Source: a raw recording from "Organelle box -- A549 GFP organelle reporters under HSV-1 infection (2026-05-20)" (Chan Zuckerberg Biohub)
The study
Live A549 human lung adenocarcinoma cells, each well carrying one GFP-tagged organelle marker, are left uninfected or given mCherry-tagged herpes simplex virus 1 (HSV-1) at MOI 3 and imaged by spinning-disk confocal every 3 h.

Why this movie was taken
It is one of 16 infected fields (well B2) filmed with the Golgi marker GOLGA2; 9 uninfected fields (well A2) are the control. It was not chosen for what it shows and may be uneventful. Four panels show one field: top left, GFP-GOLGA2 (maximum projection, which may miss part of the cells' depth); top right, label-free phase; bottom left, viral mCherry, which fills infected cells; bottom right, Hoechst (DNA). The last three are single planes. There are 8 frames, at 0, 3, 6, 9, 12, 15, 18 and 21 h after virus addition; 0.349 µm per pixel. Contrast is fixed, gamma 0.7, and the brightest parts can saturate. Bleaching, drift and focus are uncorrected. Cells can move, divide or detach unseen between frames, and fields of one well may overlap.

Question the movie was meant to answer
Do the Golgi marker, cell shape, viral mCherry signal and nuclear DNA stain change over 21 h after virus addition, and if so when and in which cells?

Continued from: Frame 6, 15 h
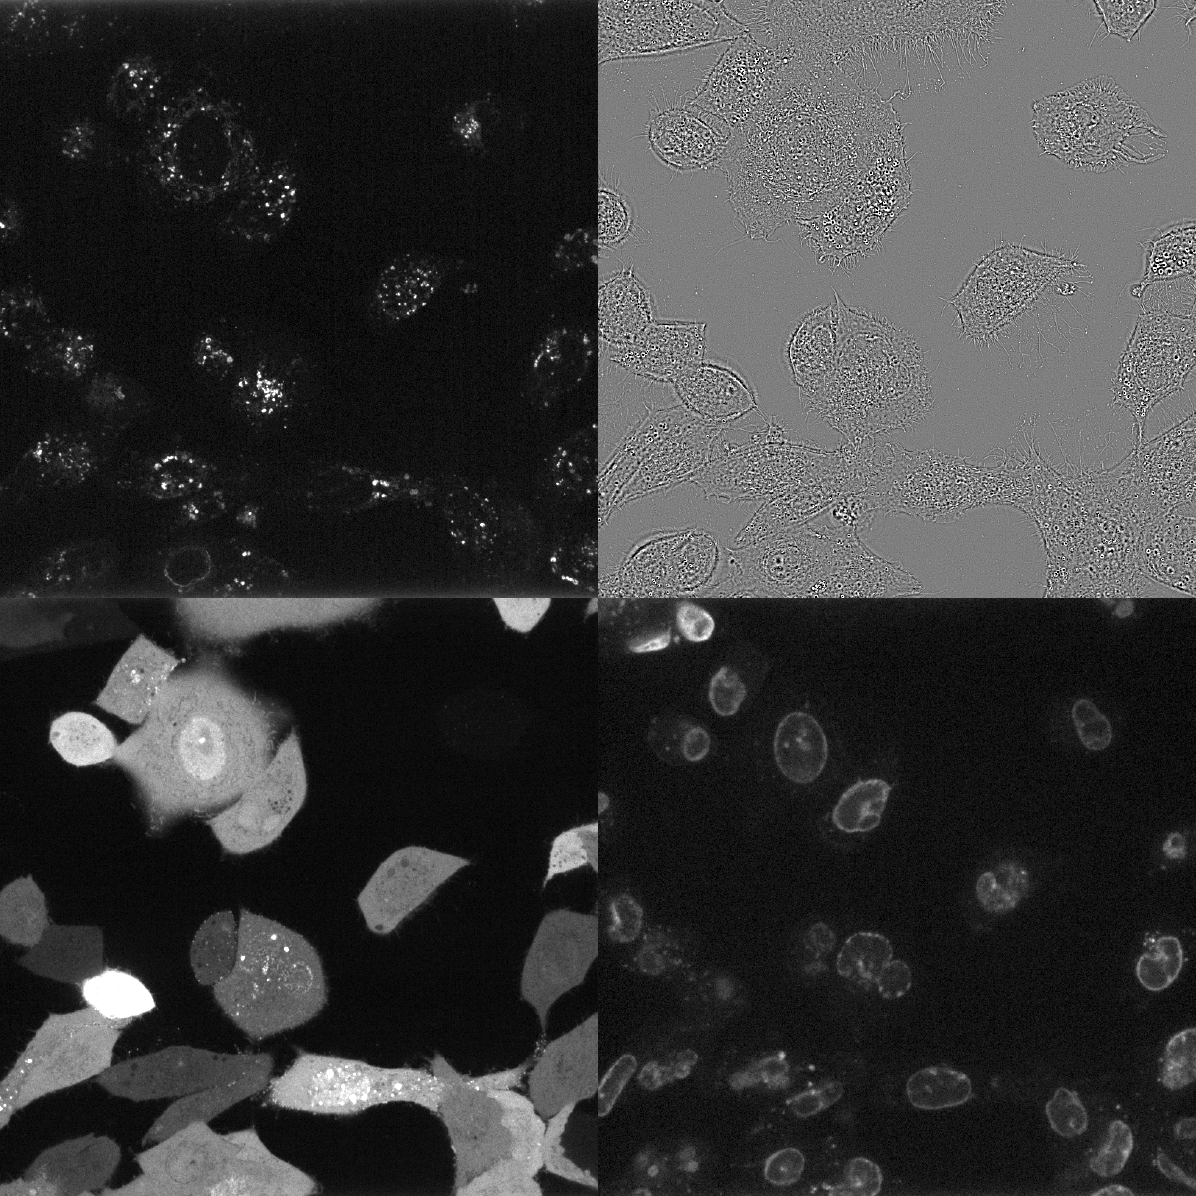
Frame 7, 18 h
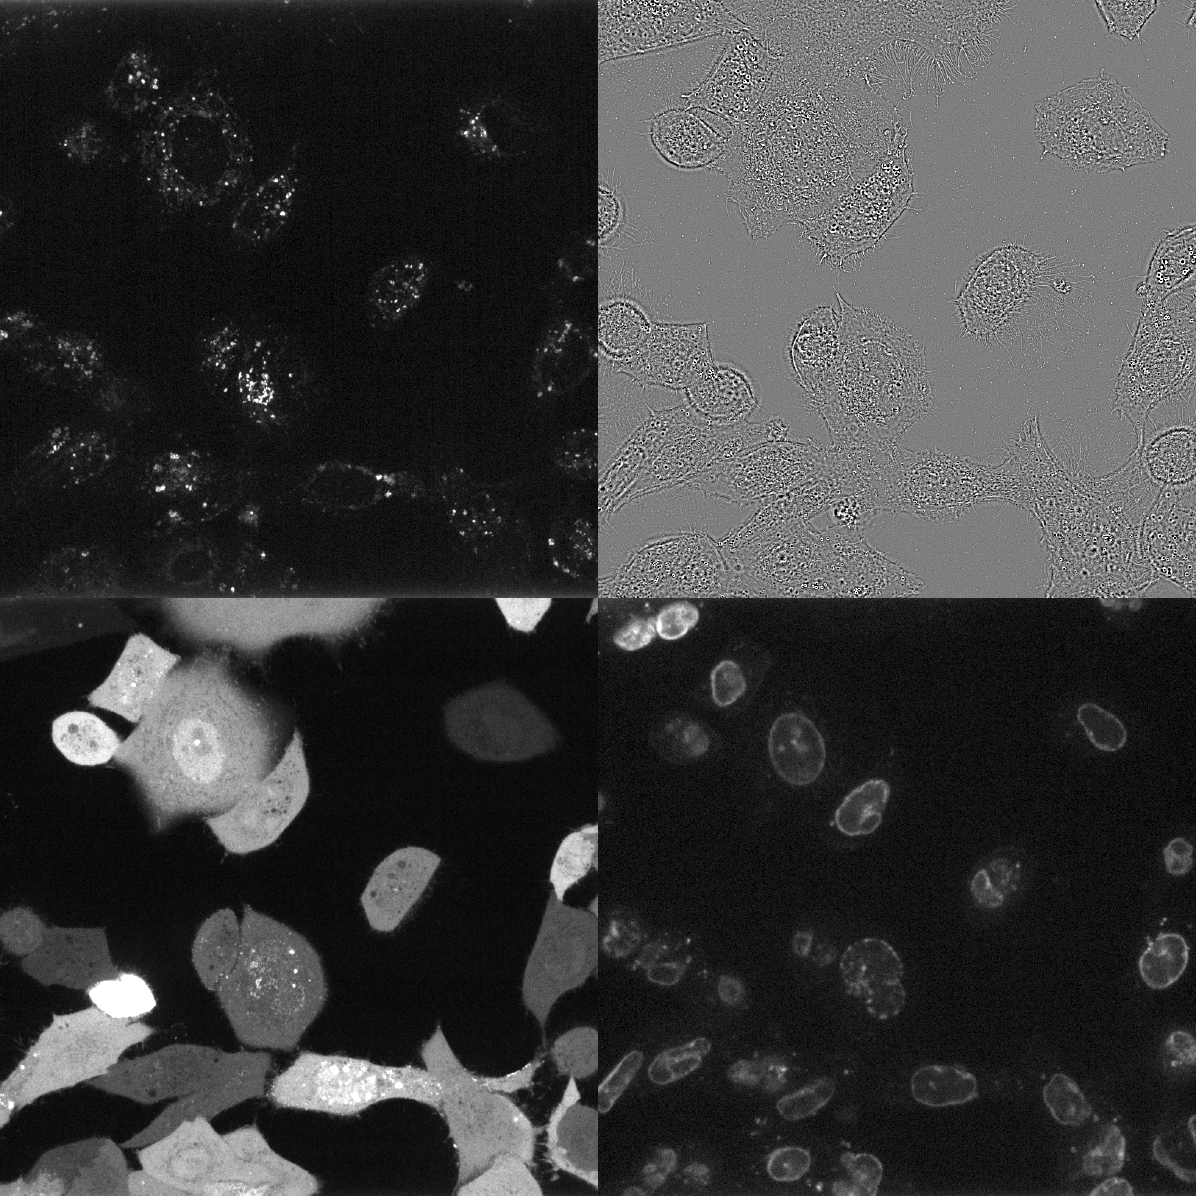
Viral expression has now unmistakably reached the upper-right cell. Its mCherry is clearly above background, and Hoechst outlines a thin rim around a dim nuclear interior, fitting host chromatin displaced by viral replication. Its GOLGA2 has loosened but stays largely on one side of the nucleus. The cell has refilled its retracted side and become a spread polygon, so, as in the leader, early contraction reversed while mCherry rose.

The central cell's Golgi has separated further into discrete puncta, and its Hoechst rim stays beaded. Its partner has brightened to nearly match it; a cleft still divides them, so separate, converging expression is likelier than fusion.

Late adhesion loss is patchy. The right-of-centre cell has pulled in its pointed end, leaving retraction fibres, and cells in the left sheet and at lower right have rounded. mCherry-excluding vacuoles have enlarged in the leader's left neighbour but not clearly in the right-of-centre cell; swollen endosomes or lysosomes are likely.

The leader, the first positive cell, stays spread and its mCherry has levelled off, so rounding does not simply track time since expression. Its nucleus is still changing: the section has grown from about 270 µm² at 6 h to about 420 µm², and the Hoechst rim has softened. In other cells the nucleus also enlarges as replication compartments expand (PMC6832731).

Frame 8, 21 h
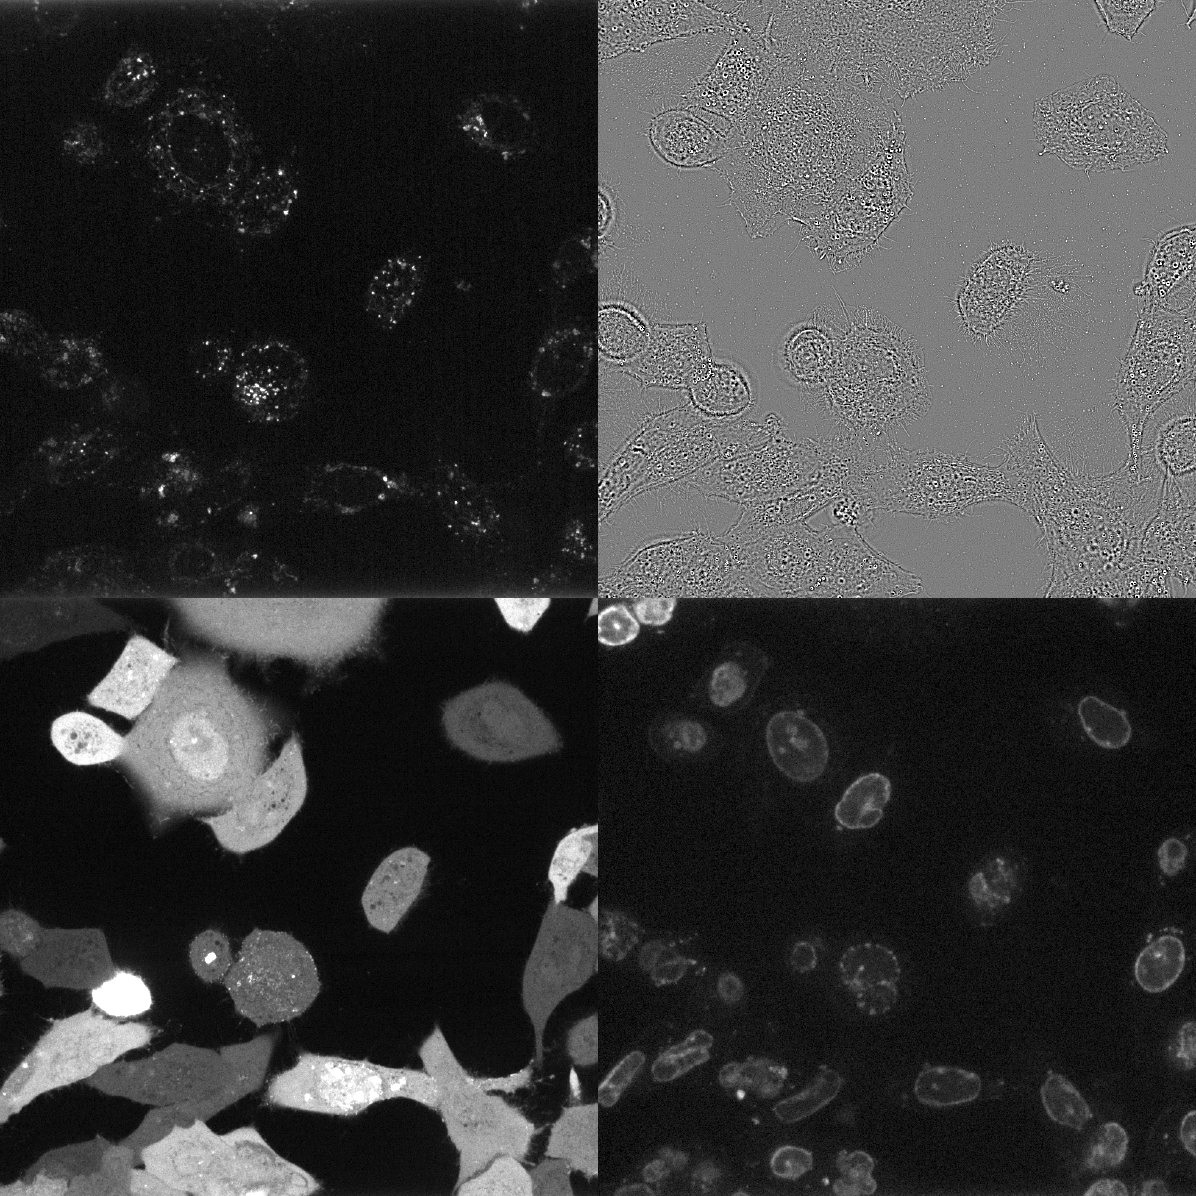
Adhesion loss has now reached the central pair. The central cell has pulled away from the sheet below into a disc ringed by retraction fibres, and its partner has become a ball. The widened cleft shows they are separate cells, not a fusion. The partner has gained one compact, very bright mCherry body, probably an aggregate or a degradative compartment. The central cell's mCherry spots are finer and reach its margin, while its Golgi puncta extend around the beaded nucleus, with a residual cluster on one side.

The upper-right cell stays fully spread as mCherry rises and GOLGA2 extends from one side into a partial ring around its rim-stained, enlarging nucleus. Continuing Golgi dispersal therefore does not require rounding. The leader's spindle neighbour also shows further scattering.

The leader's shape and mCherry have settled, its nucleus is about twice its starting area, and its Hoechst rim is now only slightly brighter than the interior. The right-of-centre cell's vacuoles are little changed. GOLGA2 is dimmer in several lower-left cells. Uninfected fields keep their GOLGA2 signal over 21 h, so bleaching is an unlikely cause; marker loss, scattering below detection or focus remain possible, and GM130 falls in HSV-1-infected brain endothelial cells (PMC6992570). By 21 h, infection is essentially field-wide, with cell-specific timing and no single order of changes.

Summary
In uninfected A549 cells, GOLGA2 helps link Golgi stacks into a ribbon, normally gathered beside the nucleus by microtubules and dynein. Most cells had this arrangement at 0 h. HSV-1 reprogrammed them out of step: mCherry was faint in one cell and at trace level in about two more at 3 h, then present in about fourteen at 6 h, most at 9 h and nearly all by 15–18 h. Compact Golgi clusters broke into separate GOLGA2 puncta, often spread around the nucleus, while Hoechst moved to a rim around a dim interior. In other work, expanding replication compartments displace host chromatin this way and the nucleus enlarges (PMC6832731); here replication is inferred, but the first-infected nucleus did double in area. Order varied. The central cell kept a clustered Golgi with faint mCherry at 6 h, whereas the upper-right cell's Golgi loosened as mCherry first became detectable at 15 h. Some cells contracted around first expression and respread, and others rounded late, including the central cell's partner by 21 h. Many stayed attached, and no lysis was evident.

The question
Largely answered for this field. All four readouts change. mCherry rises from 3 h. GOLGA2 scatters from 3 h in the earliest cell and mainly at 6–15 h elsewhere. Hoechst rims are clear by 6 h, some where mCherry is faint or absent. Shape changes from 3 h, in two phases: contraction near first expression, then patchy late rounding. The upper-right cell is the best internal comparison: mCherry-negative with a compact Golgi through 12 h, though partly retracted by then, loosened with a forming rim at 15 h, and rim-stained with a partial Golgi ring at 21 h. Two uninfected fields keep clustered Golgi and smooth, unrimmed nuclei for 21 h, divide and fill the gaps. Their GOLGA2 does not dim, so bleaching is unlikely to explain its fall here; Hoechst dims in controls too, so only its redistribution is informative. The changes are therefore infection-linked, but the viral step responsible is not shown, and 3 h sampling hides the order of events.

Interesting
1. Early contraction can reverse. The leader pulled in at 3 h with its first mCherry and respread by 6 h; the upper-right cell retracted one side at 12–15 h and respread by 18 h as mCherry rose. Another infected field also shows contraction at 3 h, with one cell respreading by 6 h and another still mCherry-negative, and two uninfected fields show no such retraction at 3 h. An entry or early-gene effect is likely, its cause uncertain. Compare mock and UV-inactivated virus at 10 min intervals.

2. An isolated cell showed infection only at 15 h. The upper-right cell may have received progeny virus from other cells, or carried a delayed input genome. Late onset is clear; the route is a guess. Add neutralising antibody after entry, or block viral DNA replication, and ask whether late positives disappear.

3. mCherry forms bright bodies in some cells. Spots fill the lower elongated cell by 12 h, part of the central nuclear rim is outlined at 15 h, and a compact body appears in the rounded partner by 21 h. They do not match GOLGA2 more than chance in the cells checked. Endolysosomes, aggregates or viral assembly sites are possible; identity is unknown. Co-image LAMP1, a nuclear-envelope marker and capsids.

